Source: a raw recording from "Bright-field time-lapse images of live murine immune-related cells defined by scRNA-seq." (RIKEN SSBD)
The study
The depositors filmed single live mouse cells, then isolated them with an automated cell picker and assigned each a type by single-cell RNA sequencing. One set covers three cell lines (T cell, leukemia, hematopoietic progenitor); the other covers primary peripheral blood mononuclear cells (CD4+ T, CD8+ T and B cells).

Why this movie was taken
It is one recording of many in a collection pairing live images with sequencing-defined cell types, and was not chosen for any event. It follows one primary CD4+ T cell in greyscale bright field (Nikon Ti2-E, 20x objective, one focal plane). There is no reporter; brightness is optical contrast and depends on focus. 30 frames, 1 min apart, 0 to 29 min. The field is a 32 x 32 µm crop, enlarged 4x (bicubic) from 100 x 100 px to 0.08 µm per pixel, with fixed contrast and no frames dropped or averaged. The crop appears to be re-centred on the cell in each frame (inferred), so travel across the dish cannot be read. No treatment, stimulus or control is recorded; medium, temperature and substrate are unknown. Fine detail is limited by the original 0.32 µm pixels.

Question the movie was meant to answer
The record states no specific question; a neutral one is what the outline, size and internal texture of this cell do, if anything, over 29 min.

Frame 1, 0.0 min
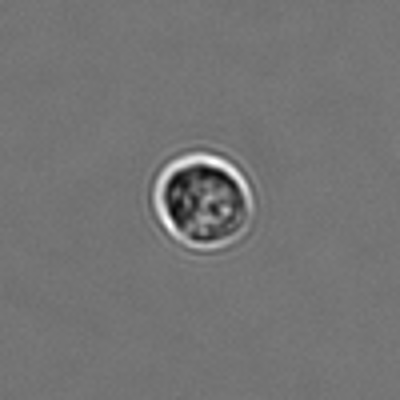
This is a single primary mouse CD4+ T cell, a circulating helper lymphocyte built around a large nucleus with only a thin shell of cytoplasm. In resting T cells generally, condensed chromatin fills most of the cell volume, a few mitochondria and vesicles sit in the narrow rim, and a cortex of actin and myosin under a membrane folded into microvilli holds the cell round. From other work, such cells lose their round shape within a few minutes of chemokine stimulation, pushing out a leading edge and a trailing uropod (PMC8173256). With no recorded stimulus, the movie simply asks whether this cell keeps or changes its shape, size and interior over 29 min.

At the start the cell is compact and unpolarised, roughly 7–8 µm across and slightly oval, as expected for a small, quiescent lymphocyte. Its smooth, unbroken edge shows no lamellipodium, uropod or bleb, so cortical tension probably dominates over protrusion. The edge is flatter and fainter along one side. This could be a local difference in cell thickness or slight tilt, but slanting illumination probably contributes, since round cells elsewhere in this collection also carry a rim brighter on one side. The mottled interior probably combines chromatin clumps with organelles, but unlabelled optics in one focal plane cannot separate them. The intact, refractile outline suggests a living cell, without proving it.

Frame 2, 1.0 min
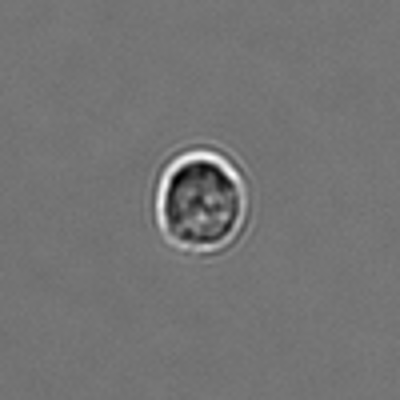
Within a minute the T cell has changed its outline without growing or polarising, and it has also shifted about 2.6 µm against the faint fixed marks in the background. It goes from about 7.8 by 7.6 µm to about 7.1 by 8.1 µm, so its projected area is nearly unchanged. One flank now has a shallow corner where the bright edge gives way abruptly to a fainter, thinner one. This could be a small local change in cortical tension, since cortical actin in animal cells typically turns over within tens of seconds (PMC6080608). An equally good explanation is that a slightly lopsided, loosely attached cell has tilted as it moved, showing a different profile.

The interior mottling has partly rearranged, although a few spots may keep their relative places. If that tentative match holds, the cell has slid or tilted slightly more than rolled; organelle movement or a small focus shift could contribute. The edge stays continuous, with no clear lamellipodium, uropod or bleb, so the shift need not be active crawling and nothing yet indicates activation.

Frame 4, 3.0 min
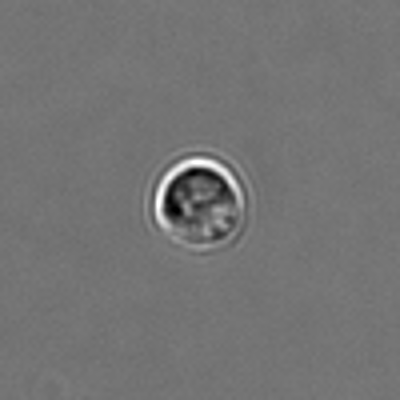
The T cell rounds up and then begins to travel, moving about 4 µm between 2 and 3 min against the fixed background marks after shifting less than 1 µm in the minute before. By 2 min the flank corner is gone and the outline is nearly circular, so that corner was a transient deformation or a passing view, not the start of a protrusion. The profile shortens from about 8.1 to 7.3 µm while its width stays near 7.1 µm. The smaller footprint could mean a taller, rounder cell or another orientation, and does not show volume loss.

At 3 min the edge is strongly two-sided: a thick refractile cap covers more than half the cell, while the opposite side, which faces the direction of travel, has a thin, faint edge and paler, granular contents. The cap lies on the same side as the brighter rim at the start, so slanting illumination probably sets where it sits. The stronger contrast now could still mean a thin pocket of cytoplasm beside an off-centre nucleus, a tilt, or early polarisation. The faint side does not project outward, so there is no clear leading edge or uropod, and drift or rolling of a loosely held round cell explains the movement as well as crawling does.

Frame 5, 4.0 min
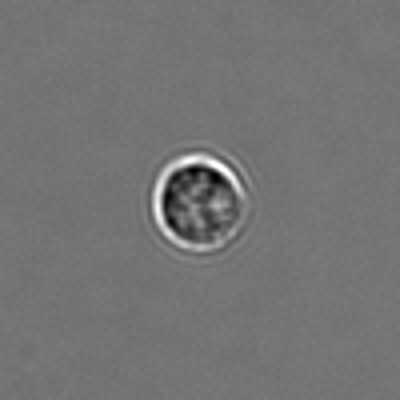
The T cell keeps travelling, about 3.7 µm in this minute on nearly the same heading, while its two-sidedness softens rather than developing into polarity. The refractile rim has spread around most of the circumference, leaving only a narrow faint sector on one flank, and its thickest part stays on the same side as before. The pale granular region has shrunk toward that flank, and the rest of the interior is now more evenly mottled. A leading edge driving this movement would be expected to hold its place and extend, so its retreat weakens the early-polarisation reading. Passive drift or rolling of a loosely held cell fits better; a small focus change could also alter the rim.

Where the bright edge meets the faint sector, the outline again comes to a shallow point, much like the corner at 1 min. That corner may be a lasting asymmetry that turns in and out of view, or a small cortical bulge that forms repeatedly. The profile is slightly larger, about 7.6 by 7.9 µm, but still within its earlier range, so swelling or spreading need not be invoked.

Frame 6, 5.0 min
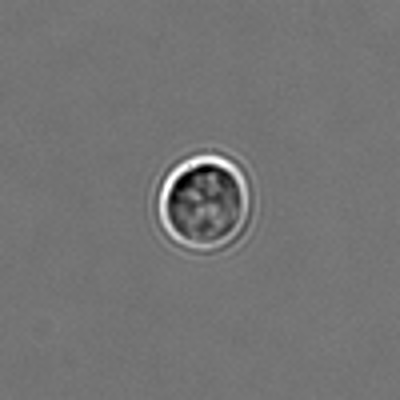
The T cell closes its outline again while still moving, about 2 µm in this minute, so the corner and faint flank seen at 4 min last no more than a minute or two, as the first corner did. A continuous refractile rim now surrounds the cell. It is still thicker on the same side as before, probably because of the lighting, but no sector is missing and the profile is a smooth oval of about 7.1 by 7.5 µm. The slight drop in area is within the earlier range and does not show volume loss.

This is the second time a corner has appeared and vanished without extending. That fits either an off-centre feature rolling in and out of view or a small cortical bulge that actomyosin pulls back in. The interior and the continued travel favour rolling: the mottling is now a few coarser pale patches around a dark centre, with no clear match to the previous pattern, although focus or internal movement could also contribute. A tiny nick in the thick rim may be a membrane fold or adhering particle, too small to identify. The cell remains rounded and unpolarised, which makes passive movement more likely than crawling.

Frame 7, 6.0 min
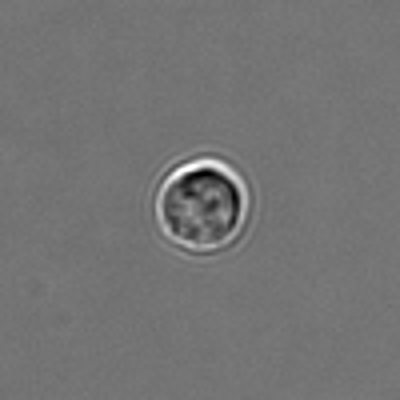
The T cell becomes slightly angular again as it moves on by about 3 µm, with a low, blunt peak on the side that carried the thick refractile rim at 5 min. The peak lies at the rear with respect to the travel, so it is not a protrusion leading the movement. The flank beside the peak is flattened or faintly dented, and a second shallow flattening lies roughly opposite. The profile changes only from about 7.0 by 7.5 µm to 7.3 by 7.3 µm, so the cell is reshaped without clear growth or spreading.

Unlike the earlier corners, this peak lies within the bright rim rather than where it meets a faint sector, so it need not be the same feature returning. Flattening in two places makes real cortical deformation somewhat more plausible, probably from uneven actomyosin tension or the membrane settling over the nucleus. Rolling of an irregular cell still competes, since the cell is travelling and the interior mottling has again rearranged beyond confident matching. The relief is close to the resolution limit, and the nick is no longer visible. No lamellipodium or uropod has formed.

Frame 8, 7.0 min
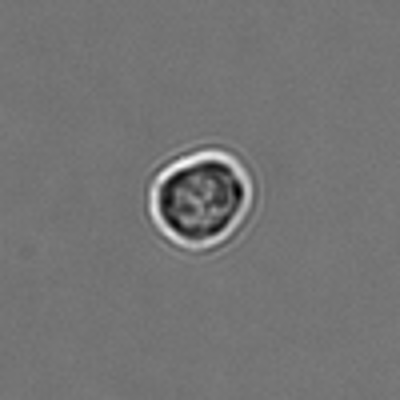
The T cell becomes more clearly angular while travelling another 3 µm or so on the same heading, and for the first time an outline feature seems to carry over from one minute to the next. The blunt peak and flattened flank of 6 min remain on the same side, with the peak broader and the flank longer and straighter. A low bulge has also appeared beyond a slight dent on the opposite side of the peak. Several flattenings and rounded corners at once favour real cortical deformation, probably from uneven actomyosin tension. A peak that holds its place while the cell moves by nearly half its diameter is also hard to square with free rolling, although a turning, irregular cell is still possible.

The profile grows from about 7.3 by 7.3 µm to 8.2 by 7.8 µm, but part of this is a thicker refractile rim, which a focus change could produce. Slight flattening or spreading is possible; swelling cannot be inferred. A dark pocket now lies under the bulge, outside a curved internal boundary. This may be cytoplasm beside the nucleus, but that is a guess. No lamellipodium or uropod is evident.

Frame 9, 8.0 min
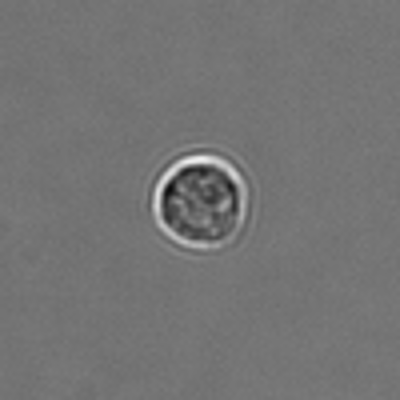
The T cell rounds up again within a minute, still moving about 3 µm, and loses the blunt peak and long straight flank that had lasted from 6 to 7 min. The profile goes from about 8.2 by 7.8 µm to 7.5 by 7.6 µm, back within its usual range, so the larger outline at 7 min was not the start of sustained spreading. The refractile rim is also thinner, so focus or cell height probably contributes to the apparent shrinkage. If the angles were true deformations, cortical tension has pulled them back. Rolling to a rounder profile would look similar.

A faint, thin-edged sector has returned on the flank below the former bulge, with pale granular contents beside it, much as at 3 and 4 min. It lies opposite the thick cap, as it did then, so the lighting probably helps decide where such a sector shows. A thinner region turning into view could still deepen it, but the mottling cannot be matched well enough to show rotation. The dark pocket is reduced to a narrow strip under the rim, so it was not a stable landmark. The faint sector does not extend outward, and the cell remains unpolarised.

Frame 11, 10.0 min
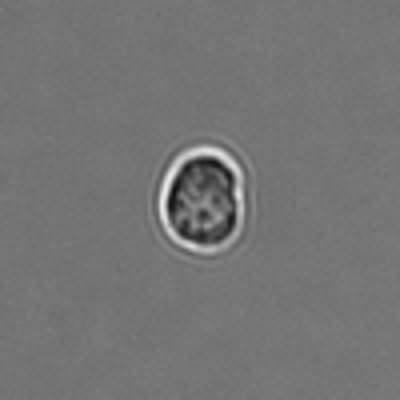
The T cell now makes its strongest shape change so far, lengthening and folding in on one flank over two minutes, while its travel slows from about 4 µm in the first minute to about 2 µm in the second. At 9 min it is slightly oval, about 7.4 by 8.0 µm, with a short, blunt, faint-edged bulge at one end, facing the way it is moving. By 10 min that bulge has merged into a smoother end, and the cell is bean-shaped, about 6.9 by 8.8 µm, with a distinct notch in one side and its long axis roughly along its path. Projected area rises only slightly, so the cell has been reshaped rather than clearly enlarged. By now it lies about 26 µm from its starting place.

A local notch combined with narrowing favours real cortical deformation more than the earlier corners did. Actomyosin contracting more strongly there could draw the surface in while displaced contents lengthen the cell. In other lymphocytes, similar constrictions can accompany early polarisation or movement; a first firmer contact with the substrate that stretches a drifting cell is another guess. An already elongated, indented cell turning side-on remains possible, especially as the mottling has reshuffled again. Both ends are broad and rounded, with no clear lamellipodium or uropod, so polarity is not established.

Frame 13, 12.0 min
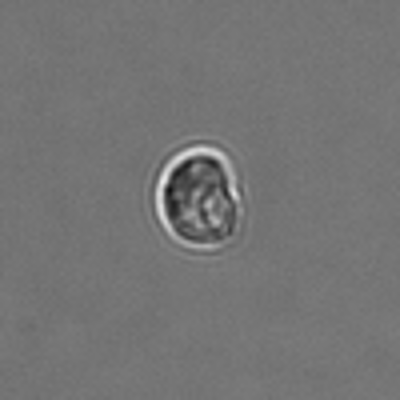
The T cell comes to a near standstill while staying elongated: after covering about 26 µm in ten minutes, it moves only about 2 µm sideways by 11 min and less than 1 µm in the next minute. It has probably become attached or lost whatever was carrying it. Its shape goes from beaned to egg-like and then two-sided. By 11 min the notch has opened into a nearly straight flank and the end nearest it has narrowed, while the profile stays about 6.9 by 8.7 µm. A pair of dark spots near the wider end seems to keep its place from 10 to 11 min. That tentative match argues against a large roll, so the notch was probably a real cortical constriction that relaxed.

The rim also begins to fade beside the wider end at 11 min, and by 12 min a broad faint sector lies there, below a small step where the bright edge stops. Pale contents behind a curved dark boundary now adjoin it, perhaps organelle-bearing cytoplasm beside the nucleus. The mottling reshuffles in this second minute even though the cell hardly moves, so turning in place, internal movement or a focus change is needed. The length, now about 8.4 µm, has outlasted earlier distortions, but the faint sector does not extend outward, so polarity remains unproven.

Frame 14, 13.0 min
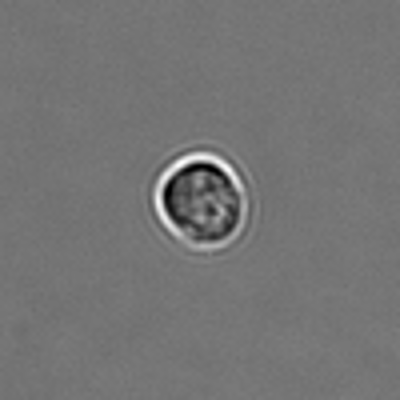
The T cell partly recoils from its elongation while staying put, shortening from about 8.4 to 8.0 µm and broadening from about 7.0 to 7.4 µm with almost no change in projected area. The small step at 12 min is gone, and the faint sector beside it now has a continuous, though thinner and dimmer, rim. This fits cortical tension evening out after a deformation, and weakens any reading of the stretched shape as a stable front–rear axis. A turn in place that brings the long axis out of view could do the same.

The rim remains two-sided: a thick refractile cap covers more than half, and the dimmer arc opposite begins at a subtle angle on each side. The cap faces the same way as it did throughout the travel, whatever the shape or internal pattern of the cell, so it probably reports slanting illumination more than a cell pole. The arc is rounded but barely projects, so it is not a convincing leading edge. The curved internal boundary has given way to a dark spot beside a pale streak, so it was not a lasting nuclear edge in this view. The stronger dark crescent beneath the cap may likewise reflect height, focus or lighting rather than moved contents.

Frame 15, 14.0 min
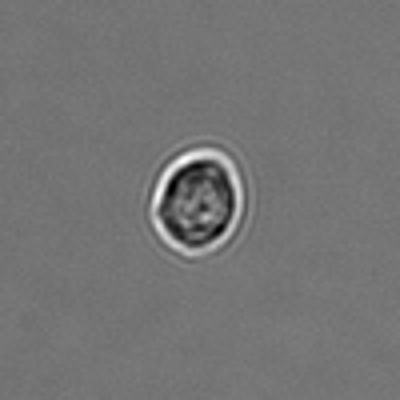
The T cell lengthens again, so the recoil at 13 min was not a return to a stable round state. It goes from about 7.4 by 8.0 µm to 7.4 by 8.7 µm and becomes angular, with one blunt corner on a flank and another at the nearby end, joined by an almost straight edge. Repeated lengthening and rounding over several minutes fits a cortex whose actomyosin tension keeps shifting, although an irregular cell turning its long axis back into view would look similar.

The dim arc has become a nearly continuous refractile rim, so the two-sidedness has again faded without an edge advancing there. At the flank corner the rim is thin and pinched, with grey contents reaching close to it, perhaps a small pocket of cytoplasm or a membrane fold. A dark spot beside a pale patch may persist from 13 min, which would argue against a large roll, but the match is tentative. Neither corner extends like a lamellipodium or uropod.

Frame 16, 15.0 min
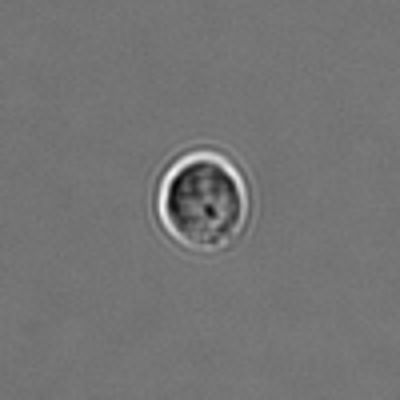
The T cell draws in again, going from about 7.4 by 8.7 µm to 7.1 by 8.0 µm and losing both blunt corners to a smooth oval. This second recoil in a few minutes fits a cortex that deforms and is then rounded up by actomyosin tension. The smaller profile does not show volume loss, partly because the refractile rim has faded at one end, making the edge there hard to place.

That fading makes the cell two-sided once more: the rim is broken near the end that carried a corner, and fine granular contents reach almost to the edge. A dark spot beside a pale patch, now sharper and slightly elongated, lies close to its position at 14 min. If it is one structure, perhaps an organelle or chromatin clump, a large roll is unlikely here, and a local change in cell height, a small tilt or a focus shift better explains the faint sector. The faint end does not protrude, so it is not a leading edge.

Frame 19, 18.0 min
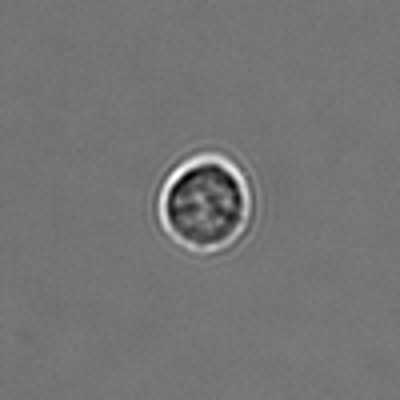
The T cell keeps its size and its place while its thin-edged region shifts along one half of the periphery and then closes. The break in the rim lies near one end at 15 min, sits more on the adjacent flank beside bright granules at 16 min, and is a narrow gap at the end by 17 min. There, pale contents reach the boundary as a tiny stub. This could be a small cytoplasmic pocket or membrane fold, but it does not extend, and by 18 min the rim is closed. All these breaks fall opposite the thick cap, where the edge is dimmest anyway, so they show local changes in cell height or edge shape rather than a region circling the cell. Their brevity still gives no support to a lasting front.

The profile dips to about 7.0 by 7.6 µm at 16 min, then returns to about 7.2 by 8.0 µm, with a blunt peak now opposite the former gap. Shifting cortical tension or a lopsided cell rocking in place could explain this. The dark spot followed to 15 min cannot be matched from 16 min onward, so it no longer argues against turning after that time, although a focus change could also hide it. No lamellipodium or stable uropod has formed.

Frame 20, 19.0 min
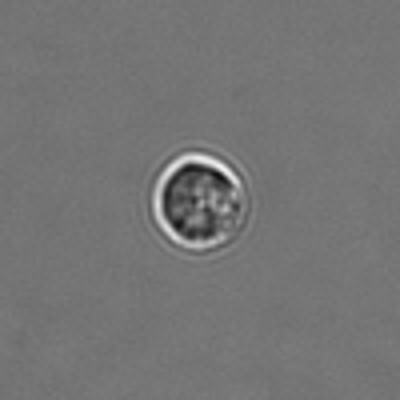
The T cell becomes two-sided again within a minute, so the closed rim at 18 min was only a pause. About a quarter of the periphery, along one flank, now lacks the thick refractile edge, and fine pale granules with a small dark spot lie close to the boundary there. These could be mitochondria or vesicles in a cytoplasmic pocket beside an off-centre nucleus, but they are unlabelled. The faint outer fringe stays smooth past this sector, so nothing suggests rupture or an advancing edge.

The blunt peak from 18 min seems to persist, slightly shifted, and the flank between it and the faint sector has straightened. A small turn carrying the peak and bringing the thin side into view would explain this, as would a local change in cortical tension or cell height. The central mottling cannot be matched well enough to decide. Size changes little, to about 7.3 by 7.7 µm, and the cell shows no lamellipodium or uropod.

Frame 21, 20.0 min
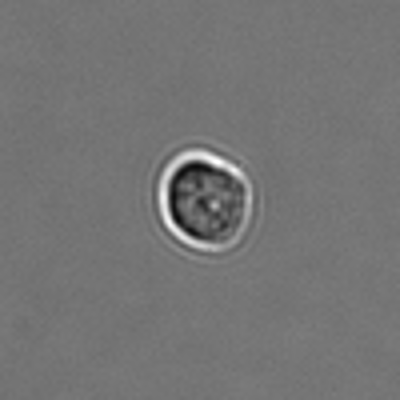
The T cell closes its rim again and slightly dents the flank that had been straightening. The shallow concavity lies between the blunt peak, which keeps its place, and a new rounded shoulder at the edge of the former faint sector. Straightening followed by denting on the same flank favours real cortical deformation, probably locally stronger actomyosin tension, over a chance view of an irregular cell. It is milder than the notch at 10 min.

The former faint sector now has a continuous but thin rim, and its pale granules near the edge are gone from view. A dark spot beside a brighter pale one near the centre may match a pair seen at 19 min; if so, a large roll is unlikely, and changed cell height, slight tilt or focus better explains the restored rim. The profile rises modestly to about 7.5 by 8.2 µm, within its earlier range. The shoulder is low and rounded, so it does not yet establish a leading edge.

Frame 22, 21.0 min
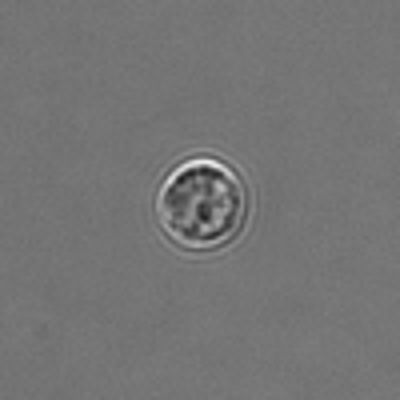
The T cell rounds up within a minute, losing the dent, the shoulder and the blunt peak together and becoming almost circular. The dent therefore did not lead to constriction or polarity. If it was a real deformation, cortical tension has evened out again, as after the earlier notch. The cell also shifts by about 1.6 µm, a larger step than in the preceding minutes. The profile falls from about 7.5 by 8.2 µm to 7.0 by 7.2 µm, but the refractile rim loses over a third of its brightness in the same minute, and in this cell a weaker rim has gone with a smaller apparent outline before. A change in focus or cell height can therefore account for the shrinkage, and volume loss cannot be inferred.

The rim stays bright only as a cap over one end, on its usual side. A small gap now opens on the flank opposite the former thin side, with pale contents close to the boundary. The former thin side remains the dimmest part of the edge, though continuous, so this is an additional gap rather than a reversal of the cell's sidedness. A large dark spot near the centre might be the earlier one, but its bright partner is gone, so the match cannot exclude turning. No protrusion has formed.

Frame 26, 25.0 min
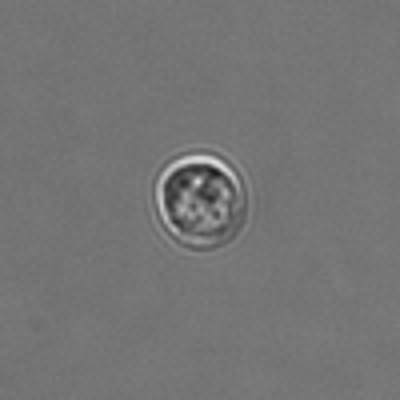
The T cell alternates between lengthening and rounding without moving away, staying within about 1 µm of the place it has occupied since about 11 min. It stretches from nearly circular to about 6.8 by 8.1 µm by 22 min, with a blunt peak and a straightened flank. It then rounds up at 23 min, lengthens more mildly at 24 min and shortens to about 6.8 by 7.1 µm by 25 min. Shifting actomyosin tension fits these one-minute reversals, as does a lopsided cell rocking in place. In other work, T cells that failed to migrate also elongated and retracted repeatedly, in step with cAMP oscillations of about 3.5 min (PMC8173256); one image a minute is too coarse to test such a rhythm here.

The refractile cap stays at one end, as it has from the beginning, so slanting illumination is its likeliest cause. The rim as a whole remains weak after the drop at 21 min, which points to a lasting change in focus or in the cell's height. The rim opens at the end opposite the cap at 22 and 24 min and closes in between. By 25 min the faint sector is confined to one flank, below a small step in the bright edge. Bright specks at the open end at 22 min, perhaps membrane folds or vesicles, do not persist. The mottling cannot be tracked, and no leading edge or uropod forms.

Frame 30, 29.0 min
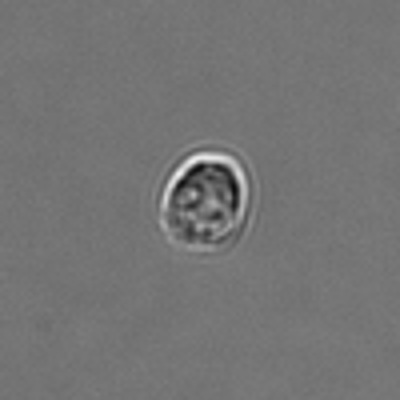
The T cell rounds up for a few minutes, then ends the movie by lengthening again. At 26 min it has a straightened flank ending at a small step. The thin edge opens there, and the rim is irregular at the end opposite the refractile cap, perhaps a membrane fold. By 27 min the rim has closed, and at 28 min the cell is still nearly round, about 7.0 µm across, with pale granules beside a faint flank. Within the last minute it becomes egg-shaped, about 6.9 by 8.0 µm, with a flattened capped end and a faint, granular sector on the other side of the opposite end.

The cap keeps the place it has had all along and so says little about the cell, but the faint sector does move across the opposite end in the last minute. This fits rocking of a lopsided cell or shifting cortical tension better than a growing leading edge, and the interior cannot be tracked to separate these. The weak rim and slightly smaller outline present since 21 min persist, so that change was lasting, though it need not be a loss of volume. Over 29 min the cell first travelled about 26 µm, then stayed in place, deforming and recovering throughout, with no sustained growth and no clear lamellipodium, uropod or division. It behaves like an intact, unpolarised lymphocyte, although the late lengthening is cut off by the end of the recording.

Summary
A CD4+ T cell is mostly nucleus with a thin rim of cytoplasm, and in lymphocytes generally an actomyosin cortex under tension keeps it round. This cell stays small and compact, about 7–9 µm across, but keeps neither one shape nor one place. Against faint fixed marks in the background it travels about 26 µm in the first 10 min, at roughly 3 µm per minute, then stops and stays within little more than 1 µm. It begins slightly oval, shows brief corners at 1 and 4 min, and becomes angular at 6–7 min before rounding up at 8 min. Its strongest change comes at 10 min, just as it slows, when it lengthens to about 8.8 µm and folds in on one flank. The notch opens by 11 min, and the cell then alternately lengthens and shortens until 15 min. A mild dent at 20 min is gone by 21 min, when the refractile rim also weakens for the rest of the movie, and further cycles end with an egg shape at 29 min. Shifting cortical tension probably contributes, but rolling or rocking of a lopsided cell and changes in height or focus remain possible. No clear lamellipodium, uropod or division appears; another CD4+ cell in this collection, imaged the same way, shows both an advancing front and a rear knob plainly.

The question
The movie answers the question partly. The outline clearly changes and recovers: compare the rounded cell at 2, 8 and 21 min with the bean shape at 10 min and the elongated forms at 12, 14 and 29 min. The projected outline shows no growth. From 21 min it is about an eighth smaller, but the rim fades at the same moment by enough to account for this, so shrinkage is not shown and volume cannot be read. The interior mottling reshuffles in most one-minute steps, both while the cell travels and after it stops, so rolling across the dish is not the only cause. Granules appear near a faint edge at 12, 19 and 29 min, but they cannot be identified or reliably followed. One focal plane at one-minute intervals cannot separate deformation from rotation or focus. With one cell and no matched control, neither typical CD4+ behaviour nor activation state can be judged.

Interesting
1. The cell travels for 10 min while round, then halts as it makes its strongest deformation. It could have drifted or rolled and then attached, with the new contact straining the cortex; active crawling is less likely without a visible front. The travel is well supported against the background marks, but its cause is a guess, and drift of the dish is not fully excluded if those marks lie in the optics. Tracking neighbouring cells and beads, with interference reflection to show contact, would test it.

2. The cell deforms and recovers within minutes, most clearly with the notch at 10–11 min. This could be local actomyosin contraction in an otherwise unpolarised cell; confidence is moderate. T cells that fail to migrate can elongate and retract in step with cAMP oscillations of about 3.5 min (PMC8173256), which this sampling is too coarse to test. Faster three-dimensional imaging of labelled actin, with and without myosin inhibition and beside fixed cells, would separate contraction from passive turning.

3. The thick refractile cap faces the same way from start to finish, while the cell travels, stops, changes shape and reshuffles its interior. It is therefore probably set by slanting illumination, and the faint, granular sector shows mainly on the dim side opposite. The coming and going of that sector may still report local thinning or organelles beside an off-centre nucleus, but its position is weak evidence for cell polarity. Filming beads under the same light, and z-stacks with nuclear and mitochondrial dyes, would separate optics from structure.

